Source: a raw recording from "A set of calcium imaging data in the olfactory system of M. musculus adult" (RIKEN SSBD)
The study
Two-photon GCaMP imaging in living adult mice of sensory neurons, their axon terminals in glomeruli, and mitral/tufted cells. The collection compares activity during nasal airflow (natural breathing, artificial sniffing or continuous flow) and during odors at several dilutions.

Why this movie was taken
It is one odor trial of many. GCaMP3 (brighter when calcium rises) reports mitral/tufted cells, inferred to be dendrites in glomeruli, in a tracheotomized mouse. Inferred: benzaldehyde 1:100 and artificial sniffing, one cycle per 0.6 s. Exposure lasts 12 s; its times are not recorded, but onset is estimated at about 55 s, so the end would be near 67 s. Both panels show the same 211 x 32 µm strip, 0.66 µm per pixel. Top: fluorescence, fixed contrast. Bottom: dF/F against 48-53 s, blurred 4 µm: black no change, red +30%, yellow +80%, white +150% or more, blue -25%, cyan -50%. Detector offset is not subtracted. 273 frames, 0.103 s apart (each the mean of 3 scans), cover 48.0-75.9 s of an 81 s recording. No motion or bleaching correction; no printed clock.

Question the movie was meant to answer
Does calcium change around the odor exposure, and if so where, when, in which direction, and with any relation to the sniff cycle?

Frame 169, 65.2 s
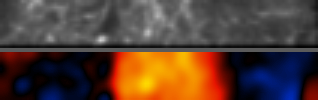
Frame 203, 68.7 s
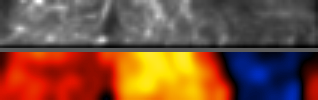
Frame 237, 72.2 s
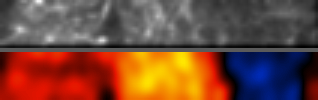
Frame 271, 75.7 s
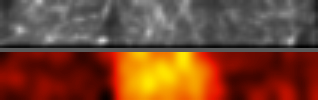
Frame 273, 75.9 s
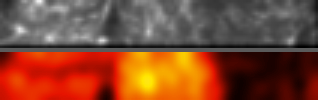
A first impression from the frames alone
The middle glomerulus switches from sniff-locked pulses to nearly tonic excitation about 12 s after odor onset, and the tonic state lasts to the end. Frames and notes: calcium swings about 20% per sniff during the odor. At 67-67.5 s it climbs from about 43% to nearly 80%, then holds at 52-80% with a swing of at most 10%, later 3-5%, through 75.9 s. Slow GCaMP3 decay cannot produce this, because the same tuft fell 15-20% within each sniff earlier. Indicator saturation is unlikely, because the tuft reached about 117% at 56.9 s. Odor carried in by each sniff should keep the rhythm. Inference: the drive changes kind, to persistent sensory firing, recurrent dendritic or tufted-cell excitation, or release from depolarization block. The notes find the same 12 s delay in three repeats, which favors a link to odor offset. Other glomeruli with tonic or late glutamate after odor have been described, so the loss of sniff-locking is more unusual than the persistence.

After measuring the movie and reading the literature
Odor's end swaps rhythmic for steady activity
In one smell-processing unit of the mouse brain, in 4 of 4 recordings, calcium rises and falls with every sniff during a 12-second odor, but when the odor should be ending it jumps and then stays high almost without rhythm for at least 8 seconds, although a neighboring unit shows that the sniffing continues.

What is missing comes first. There is no stimulus record, blank trial, second odor duration or sensory-input signal, and every odor began at the same sniff phase. The movies show what happened; they cannot settle why.

What happened is clear in 4 of 4 movies of one glomerulus. Late in the benzaldehyde exposure its mitral/tufted dendrites swing once per sniff by about 0.15 dF/F. About 12 s after onset, in movie 16, they climb from 0.44 to 0.79 and then stay near 0.6 with a swing of about 0.03. Sniff-band amplitude falls 7- to 18-fold, leaving a small rhythm clearly above noise only in movie 16. Onset varied by 0.6 s between trials, but the switch followed it by 12.09-12.10 s each time. It is thus tied to the stimulus, almost certainly to its end.

The left glomerulus keeps its rhythm in unbroken phase, so sniffing continued. The indicator followed full swings at higher signal earlier. Motion is below 0.1 µm, and averaging three scans hardly dents a 1.67 Hz rhythm. Display projection could not remove it from one glomerulus while leaving it in the next. The excerpt ends at 75.9 s, so duration beyond that is unknown.

The level is less certain than the rhythm. The dark gap also brightens at the switch. After subtracting it, the immediate jump survives in 4 of 4, but a lasting rise in only 1 of 4. Without subtraction the plateau clearly exceeds the late-odor peaks in 2 of 4.

Loss of locking alone is expected: before odor this glomerulus hardly follows clean air. The informative detail is how the change starts. In 4 of 4 the dendrites make their usual rise and then the expected fall is missing, with larger departures than placebo points within the odor, though one placebo run in movie 18 was longer than the real one. At nearly the same time the left glomerulus, damped through the odor, is released. I therefore favor a tonic drive that each odor-laden sniff had been cutting into (0.5). Inhibition in the bulb and over-driven sensory neurons would look alike. Lingering odorant with phasic input gone (0.25) and a fresh OFF excitation (0.17) remain open, and the single offset phase means the missing fall could be coincidental.

Tonic versus sniff-coupled drive and slow returns after odor are known, nearest in PMC8059884. What is left as new is the switch between the two modes within one glomerulus. The likely source paper could not be read. Odors of 6 and 12 s ending at varied sniff phases, with sensory-axon imaging, would decide.

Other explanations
1. Peripheral version of the release (about 0.2, inside the 0.5): each strong odor inhalation over-drives sensory neurons so their output falls; residual odorant then holds them in tonic firing. For: R is strongly driven, then silent, and pulses again only from about 75 s. Against: L needs a separate cause. Not separable here.
2. Lingering odorant or persistent firing, with phasic input gone (about 0.25). For: without odor, sniffs barely drive M (0.01-0.03 before odor), so loss of locking is expected; gap-subtracted plateau is near the late-odor mean in 3 of 4. Against: it predicts no abrupt jump and loss of a rise first; a jump and a lost fall are seen in 4 of 4.
3. New excitation at offset, a true OFF response or recurrent excitation (about 0.17). For: jump in under 0.6 s; a coincidence with the fall cannot be excluded, since offset has one phase. Against: plateau exceeds odor peaks in only 2 of 4.
4. Airflow change or valve artefact (about 0.05). Against: L frequency, phase and amplitude continue.
5. GCaMP3 saturation or slow decay (<0.03). Against: full swings at higher signal at 57-60 s (mean 1.22, swing 0.45); the signal rises.
6. Motion, focus or stray light: <0.03 for the lost rhythm. Stray or out-of-focus light may contribute part of the rise in level (gap and edge rise too), but R does not rise.

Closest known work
Nearest opened: PMC8059884 (Moran et al. 2021, passages): glutamate on mitral/tufted dendrites is sniff-coupled or tonic depending on glomerulus and odor; some glomeruli show prolonged increases returning slowly after offset. Left as new: the switch from locked to tonic at offset within one glomerulus, starting with a jump.
PMC8578712 (passages): glutamate-receptor block turns suppressive mitral/tufted responses into slow tonic increases; pharmacology, not offset.
PMC3578271 (passages): OFF responses in juxtaglomerular neurons following odor duration; transient, other cells.
PMC3610170 (passages): apparent offset responses from sniff bursts in awake mice; sniffing is constant here.
PMC6397952 (passages): mitral/tufted cells that respond to concentration decrements.
Not readable: PMC3761593 (Patterson 2013, odor afterimage), PMC3098702, Matsumoto 2009 (persistent mitral discharge; title seen in a check only).

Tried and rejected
- Saturation, duplicated frames, drift: none that matters. Registration of the pre-odor image failed in 16 and 20 (brightness pattern differs).
- Frequency doubling: none.
- Different pixels for pulses and tonic state: rejected at this resolution; finer mixing open.
- Locking hidden by averaging over the region: pixelwise post-odor median 0.03-0.06 against 0.28-0.35. Averaging 3 scans cuts a 1.67 Hz swing by only about 5% (calculation) and equally before and after.
- Positive control: the same fit finds L's rhythm at 0.21-0.28 in the same window.
- Gap subtraction: kept the jump, removed most of the lasting rise. The gap is itself contaminated by L and M blur, so it may over-correct; its own rhythm makes the gap-subtracted swing (0.02) unreliable.
- My first claim that the plateau sits at or above former peaks was narrowed to 2 of 4.

